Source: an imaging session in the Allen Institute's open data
# The grey screen is not blank: interneurons in visual cortex keep a trace of the last picture and the last reward

A mouse watches a photograph flash again and again, with half a second of grey between flashes. The grey is always the same, but the inhibitory neurons of its primary visual cortex do not treat it that way. In the session described here, each photograph held these cells at a level of its own, and that level lasted through the grey. One group, which becomes active between flashes and might be taken for a simple timer, revealed which of eight pictures was being repeated 97% of the time while the mouse ran.

The same cells carried a second trace. A drink of water left them subdued for a few seconds after the mouse was running again and their neighbours had recovered. Then, 49 minutes in, the mouse gave up the task but went on running in bouts, which showed that their rhythm does not need a working animal. All of this comes from one hour in one mouse.

## The circuit and the task

Other work divides cortical interneurons into a few families. Parvalbumin (PV) cells inhibit the bodies of excitatory neurons, and somatostatin (SST) cells inhibit their dendrites. Vasoactive intestinal peptide (VIP) cells mainly inhibit SST cells and are inhibited by them in return. Layer 1 holds further types. In this mouse, a four-month-old female, the calcium indicator jGCaMP8s was targeted to all inhibitory neurons. The families were therefore seen together, but no cell's family is known.

Eight planes, 32 to 304 µm deep, were imaged about 11 times a second. They held 462 active cell bodies, after likely duplicates between planes were set aside. Activity is given as the percentage rise of fluorescence over baseline (ΔF/F). Differences are in percentage points, with standard errors after ±. Fluorescence outlasts firing, so where timing matters, firing was also estimated by discounting a decay of about 1.7 s.

The mouse was at the natural-image stage of training in a change detection task. One of eight pictures appeared for 250 ms every 750 ms, and licking when the picture changed earned water. No flashes were omitted. For 49 minutes the mouse reported 162 of 212 changes (76%), typically after 0.51 s, and licked at only 3 of 31 sham changes, although early licks cut short 57% of its trials. It then missed all of the last 51 changes. It ran for 77% of the hour, typically at 30 cm/s.

## 1. Two groups of interneurons take turns

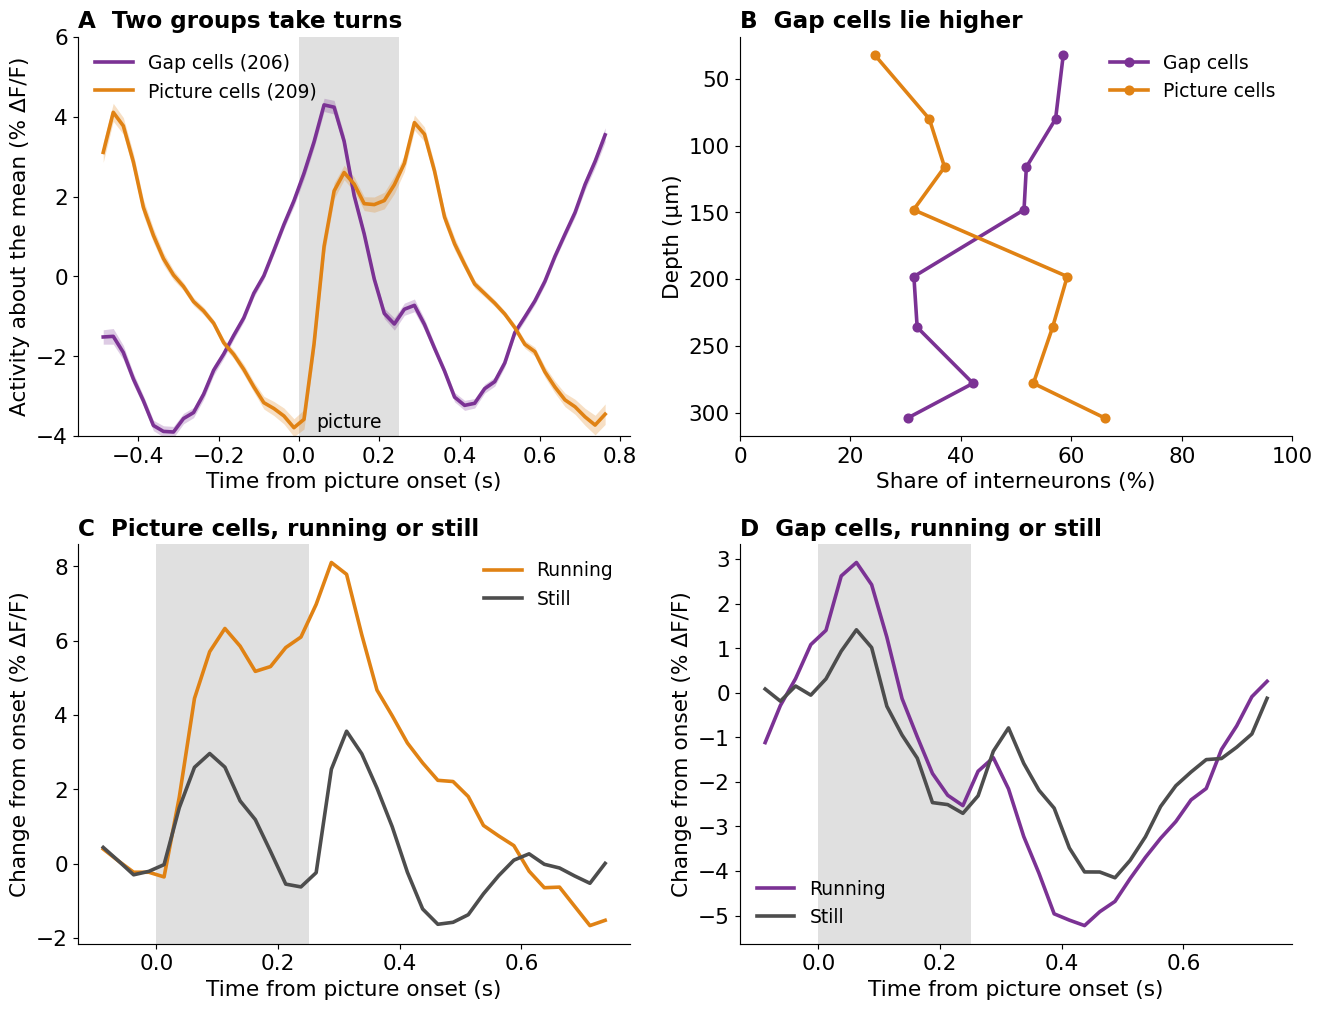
Nine in ten interneurons followed the flashes in one of two ways (panel A). In 206 cells, here called gap cells, activity climbed by 4.8 points late in the grey gap. It peaked about 90 ms into the next picture and then fell while the picture was still on. In 209 others, the picture cells, activity rose by 6.0 points with each picture, reaching half its first peak in about 55 ms, and sank during the gap. The groups are the two sides of a continuum. Even so, cells sorted on half of the flashes kept their direction on the other half, and scrambled flash times produced at most two gap cells.

Suppression by a picture was the other face of the ramp. Of 115 cells pushed below their pre-picture level, 111 were gap cells. Gap cells made up 54% of interneurons in the upper 150 µm and 34% below, while picture cells went from 32% to 59% (panel B). The ramp arose in the cell bodies, since the surrounding mesh of fibres, the neuropil, did not ramp.

Identified VIP cells ramp between familiar pictures in this task and are suppressed by them (Garrett et al., 2020, eLife). Gap cells probably include many VIP cells, along with layer 1 types, and picture cells are probably mostly PV and SST cells. The simplest mechanism is that each picture recruits the picture cells, which inhibit the gap cells and then release them.

## 2. Running turns two brief pulses into a sustained response

In the last 20 minutes the mouse alternated between running and standing. Running raised activity in 402 of the 462 cells and lowered it in only 5. Gap cells went from 8% to 38%, and picture cells from 6% to 26%. This agrees with the finding that running excites VIP, SST and PV cells alike during visual stimulation (Pakan et al., 2016, eLife).

Running also changed the shape of the response (panel C). In the still mouse, picture cells as a group gave one pulse 80 ms after the picture appeared and another about 55 ms after it vanished. Between the two they fell back to their starting level, although the picture was still there. In the running mouse they were 5.8 points above that level at the same moment. The second pulse went the other way, rising about 4 points at rest and 2 during running. Gap cells kept their rhythm in both states, with a ramp of 2.8 points at rest and 4.3 during running (panel D).

So at rest this inhibition marks the beginning and end of a picture, and during running it covers the whole picture. Running probably makes the excitatory drive more sustained. Acetylcholine reaches visual cortex during locomotion and is one candidate, although stimulating its axons enhanced responses in layer 5 and not in layer 2/3 (Yogesh and Keller, 2024, eLife). Because all flashes had the same length, the second pulse could also be a rebound timed from picture onset.

## 3. Each picture sets a level that lasts through the gap

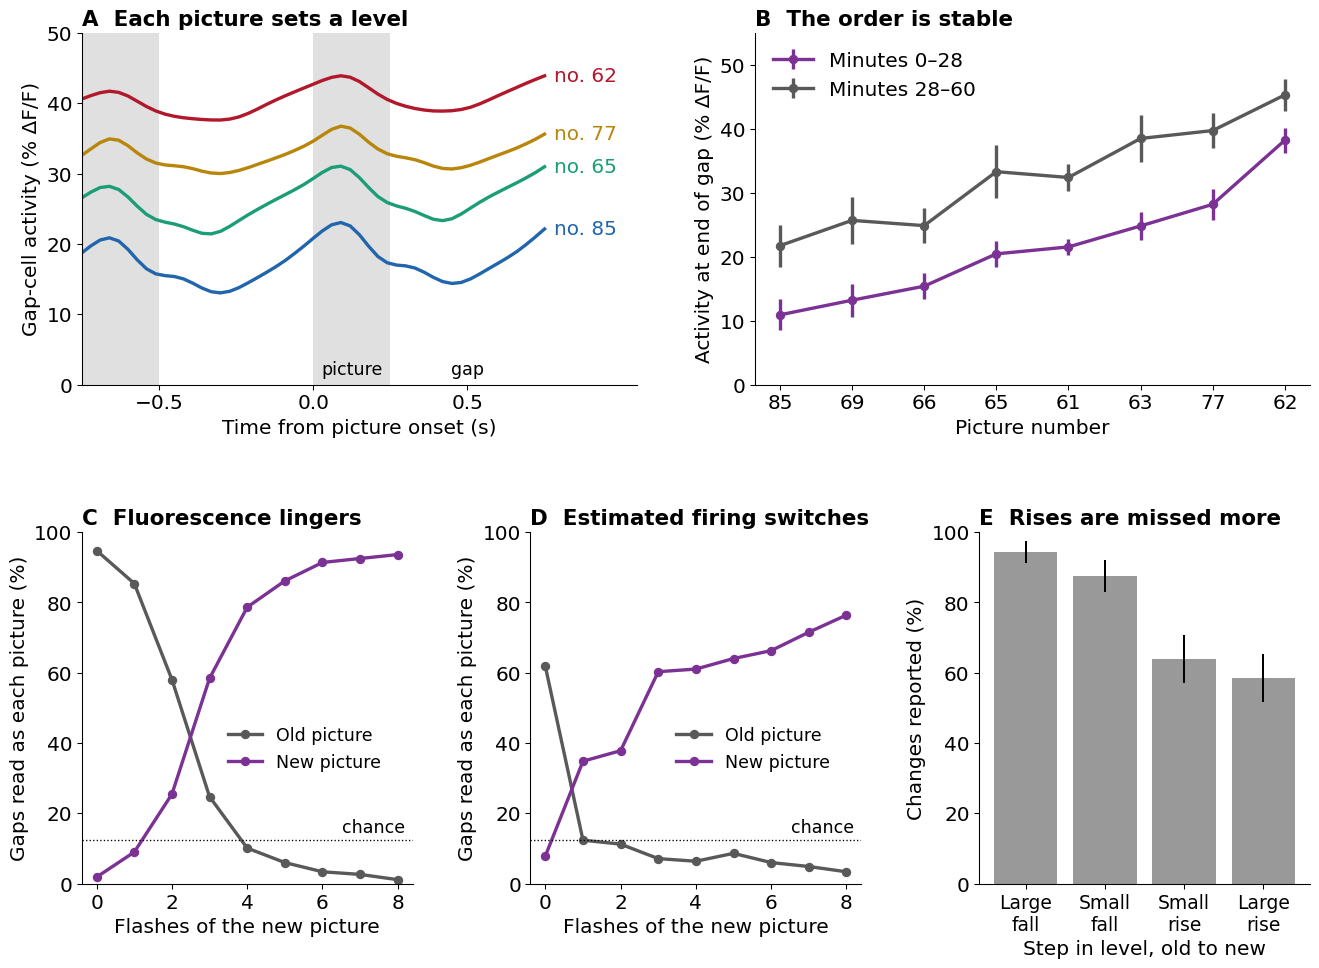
The ramp rode on a standing level (panel A). At the end of the gap, gap cells averaged 43% when picture 62 was being repeated and 20% when it was picture 85, after allowing for speed, time in the session and recent rewards. That difference is about three times the swing of a flash cycle, partly because calcium piles up over flashes. Picture cells also had standing levels, from 9% to 25%. In 455 of the 462 cells, the level depended on the picture more than shuffled labels allow. The gap cells' levels in the two halves of the session correlated at 0.98 (panel B).

Part of this was shared: 251 cells were most active with picture 62. But the common profile accounted for only 31% of the picture-related variation among gap cells. The rest differed between cells and depths. Picture 66, for example, held gap cells in the top three planes 12 points below their average, and those at 200 to 240 µm about 3 points above it.

As a result, the last 200 ms of a single gap identified the repeated picture. In the running mouse, a readout of gap cells was right on 97% of held-out gaps, where chance is 12.5%. Picture cells did better still, at over 99%. In the still mouse, the same gap-cell readout fell to 54%.

The obvious rival is the indicator's afterglow from the last flash. That could explain much of the effect in picture cells, whose picture-specific pattern faded by 12% over a quarter of a second of grey. In gap cells the pattern did not fade, ending that interval at 102% of its starting strength. Their estimated firing differed most between pictures late in the gap, when it identified the picture 77% of the time. This points to a continuing input.

Other rivals did poorly. The mouse's running pattern identified the picture only 19% of the time. The neuropil identified it 78% of the time, but removing its share from each cell left accuracy at 96%. Changes in blood volume can alter average fluorescence by around 1% (Yogesh et al., 2025, eLife), which is far too little. Pupil size and gaze were not available, and they remain real alternatives.

One guess is that the standing level reflects an afterimage. A picture shown for a third of the time should adapt the retina and thalamus to its light and dark regions, so that uniform grey acts as a faint negative of it. VIP cells prefer low-contrast stimuli (Millman et al., 2020, eLife) and would be well placed to respond to such a ghost.

## 4. A new picture probably replaces the trace within one flash

After a change, the gap cells' fluorescence was slow to let go (panel C). It still matched the old picture in 85% of first gaps and 58% of second gaps, and the new picture led only from the third. But slow calcium is enough to explain this. The old pattern faded with a time constant of about 2.5 s, much like the cells' own fluctuations unrelated to any picture.

Estimated firing switched at once (panel D). In the first gap it matched the new picture on 35% of changes and the old one on 12%, which is chance. When the mouse missed the change and kept running, the figures were 50% and 12%. Gap cells therefore seem to describe the picture just seen, although some of the older one would remain if their calcium cleared in a second or less.

A trace of the last picture is what a change detector needs, and there is a hint of a link to behaviour (panel E). The mouse reported 94% of the changes that led to a much lower standing level and 58% of those that led to a much higher one. It caught only 18 of 46 changes from the other six pictures to the two highest, 62 and 77. It caught 44 of 46 in the opposite direction, so the same pairs were easy one way and hard the other.

The evidence stops short of a cause. The asymmetry rested mainly on those two pictures, and with only eight pictures the relation could be chance (p = 0.06). Once the pictures were accounted for, gap-cell activity just before a change did not reliably predict success. Some property of the pictures, such as local contrast, may set both the level and the difficulty.

## 5. A reward leaves gap cells subdued for seconds

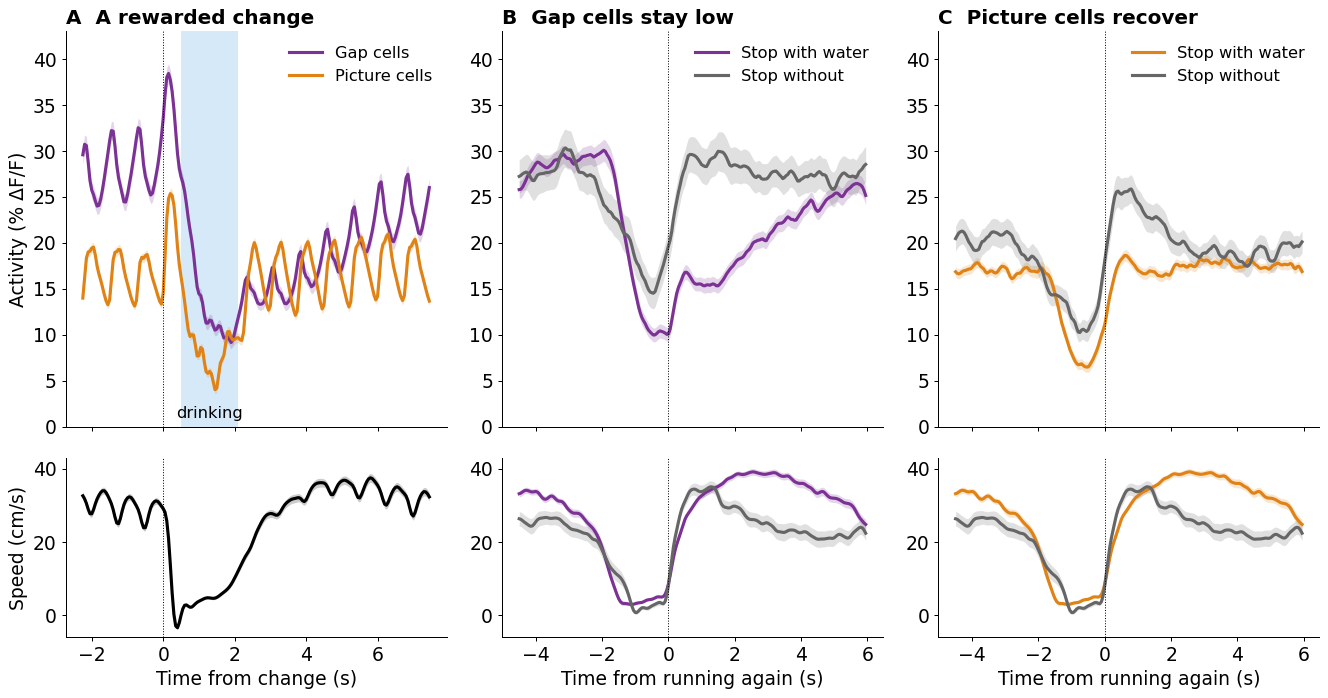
When the mouse stopped to drink, most of the inhibitory population fell quiet (panel A). One to two seconds after a rewarded change, 390 cells (84%) were below their earlier level and only 22 were above it. Much of this is expected from stopping.

The two groups parted when running resumed. Four to five seconds after the change, the mouse had finished drinking and was running faster than before, at 35 against 29 cm/s. Picture cells as a group had fully recovered (17% against 16% before). Gap cells stood at 18% against 28%, allowing for the new picture's level, and 164 of the 206 were still significantly low. The deficit was twice as large in the upper 150 µm as below, and over half of it had gone by seven seconds.

Stopping alone did not do this (panels B and C). Rewarded and unrewarded stops both lasted about 1.8 s. One to 2.5 s after the mouse set off again, gap cells were down 12.4 ± 0.8 points following 145 rewarded stops, but only 3.0 ± 1.9 following 58 unrewarded ones. Nor did the change of picture do it, since missed changes left a deficit of just 1.0 ± 1.9. Water and the long bout of licking that goes with it could not be told apart.

Slow calcium probably stretches this dip. In estimated firing, the difference lay mainly in the first second of running, when gap cells were 26% above their earlier rate after an ordinary stop and 44% below it after a drink.

The dip is unexpected if gap cells are largely VIP cells. In mice learning an auditory task, reward activated most VIP cells across the cortex (Szadai et al., 2022, eLife). Here, only 22 gap cells were raised in the first half second of drinking, and 6 over the following second. The difference may be that this mouse interrupted fast running to collect a well-predicted reward. A guess is that drinking briefly withdraws an arousal-related input that gap cells need in addition to the running signal.

## 6. A new picture lifts both groups for one flash

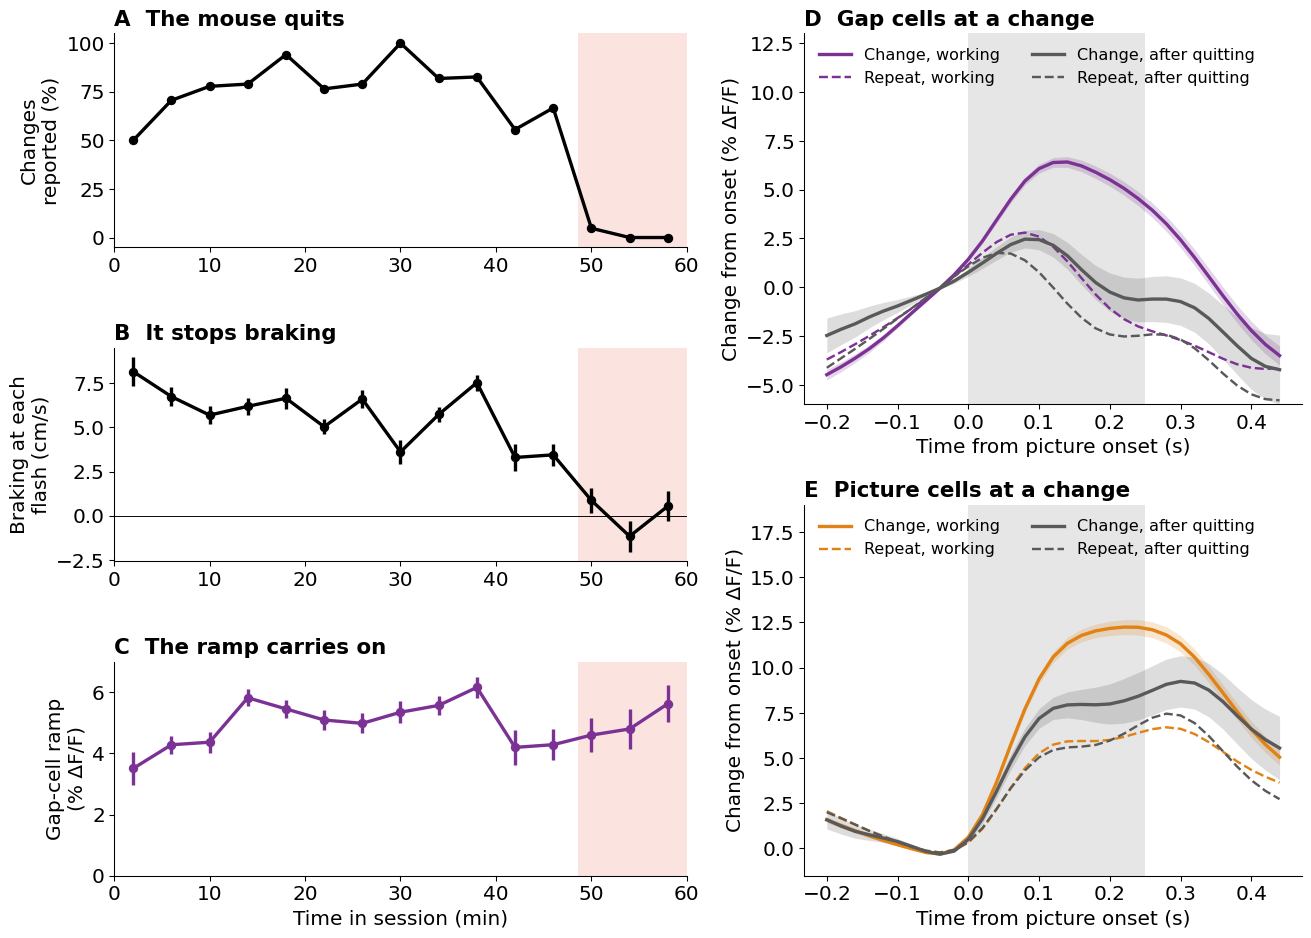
The alternation between the groups broke down when the picture changed (panels D and E). In the working mouse, a repeated picture lowered gap cells by 1.6 points, measured 150 to 350 ms after onset, whereas a new one raised them by 4.3. The response of picture cells nearly doubled, from 6.6 to 12.3 points. In all, 239 cells responded more to a picture when it was new, and 73 responded less. The extra response began well before the lick. After missed changes, where drinking did not intrude, it was gone by the second flash.

It reflected the picture more than the action. In gap cells, the excess over a repeat was 6.2 points on hits and 5.1 on misses. It was only 0.7 when the mouse licked at an unchanged picture, and absent when it braked hard without licking. A modest link to choice appeared when the pictures involved were taken into account, with hits exceeding misses by 2.5 ± 1.0 points.

Probably a new picture arrives through excitatory synapses that repetition has not weakened, and this fresh drive briefly outweighs the inhibition that gap cells receive.

## 7. When the mouse quits, the ramp stays

While it worked, the mouse braked slightly at every flash, by 6.2 cm/s over the first 40 minutes, as though preparing to stop for water. Gap cells might therefore have been following its legs, or its hope of reward. The end of the session tested both ideas (panels A to C). After the last reward, the mouse licked only occasionally. Its running bouts were as fast as before (34 against 33 cm/s), but the braking fell below 1 cm/s. The ramp was unchanged, at 5.0 points against 5.2, and gap cells still identified the picture 96% of the time.

Their response to change was weaker. The excess over a repeat fell from 6.0 ± 0.4 points to 1.8 ± 1.1, in the 28 late changes that found the mouse running. But it had already slipped from about 7 to 5 points while the mouse worked, and the further drop could not be reliably separated from that trend. The excess in picture cells also shrank, from 5.5 to 2.3, and it too had been declining all session. That engagement amplifies the response to change remains a guess, because quitting came together with time and satiety.

The interneurons did not simply wind down. Activity during running doubled between the first 20 minutes and the period after quitting, from 22% to 44% in gap cells and from 16% to 30% in picture cells. The rise was gradual, and slow drift in the recording may contribute to it.

The likely reading is that the flashes themselves generate the ramp. One observation complicates this. In the first two minutes, while the mouse licked impulsively, the ramp was absent (0.3 ± 0.5 points), although it was in place by the fourth minute. It may need a short exposure to the rhythm, or a settled animal.

## What this suggests about the circuit

In this mouse, the flash-by-flash rhythm was only part of what the superficial interneurons did. Running moved gap cells by about 30 points, the identity of the repeated picture by up to 23, and a recent reward by about 10, against a ramp of 5. Slow calcium understates the rhythm, however: estimated firing varied nearly threefold within a flash cycle and less than twofold between pictures. Each flash arrived in a cortex whose inhibition had already been shaped by the previous picture and by what the mouse had just done. Whether excitatory neurons use that setting to detect change is unknown. A longer gap, watched together with the pupil, would help to show whether the trace is an afterimage, a state of the eye or something the cortex holds for itself.

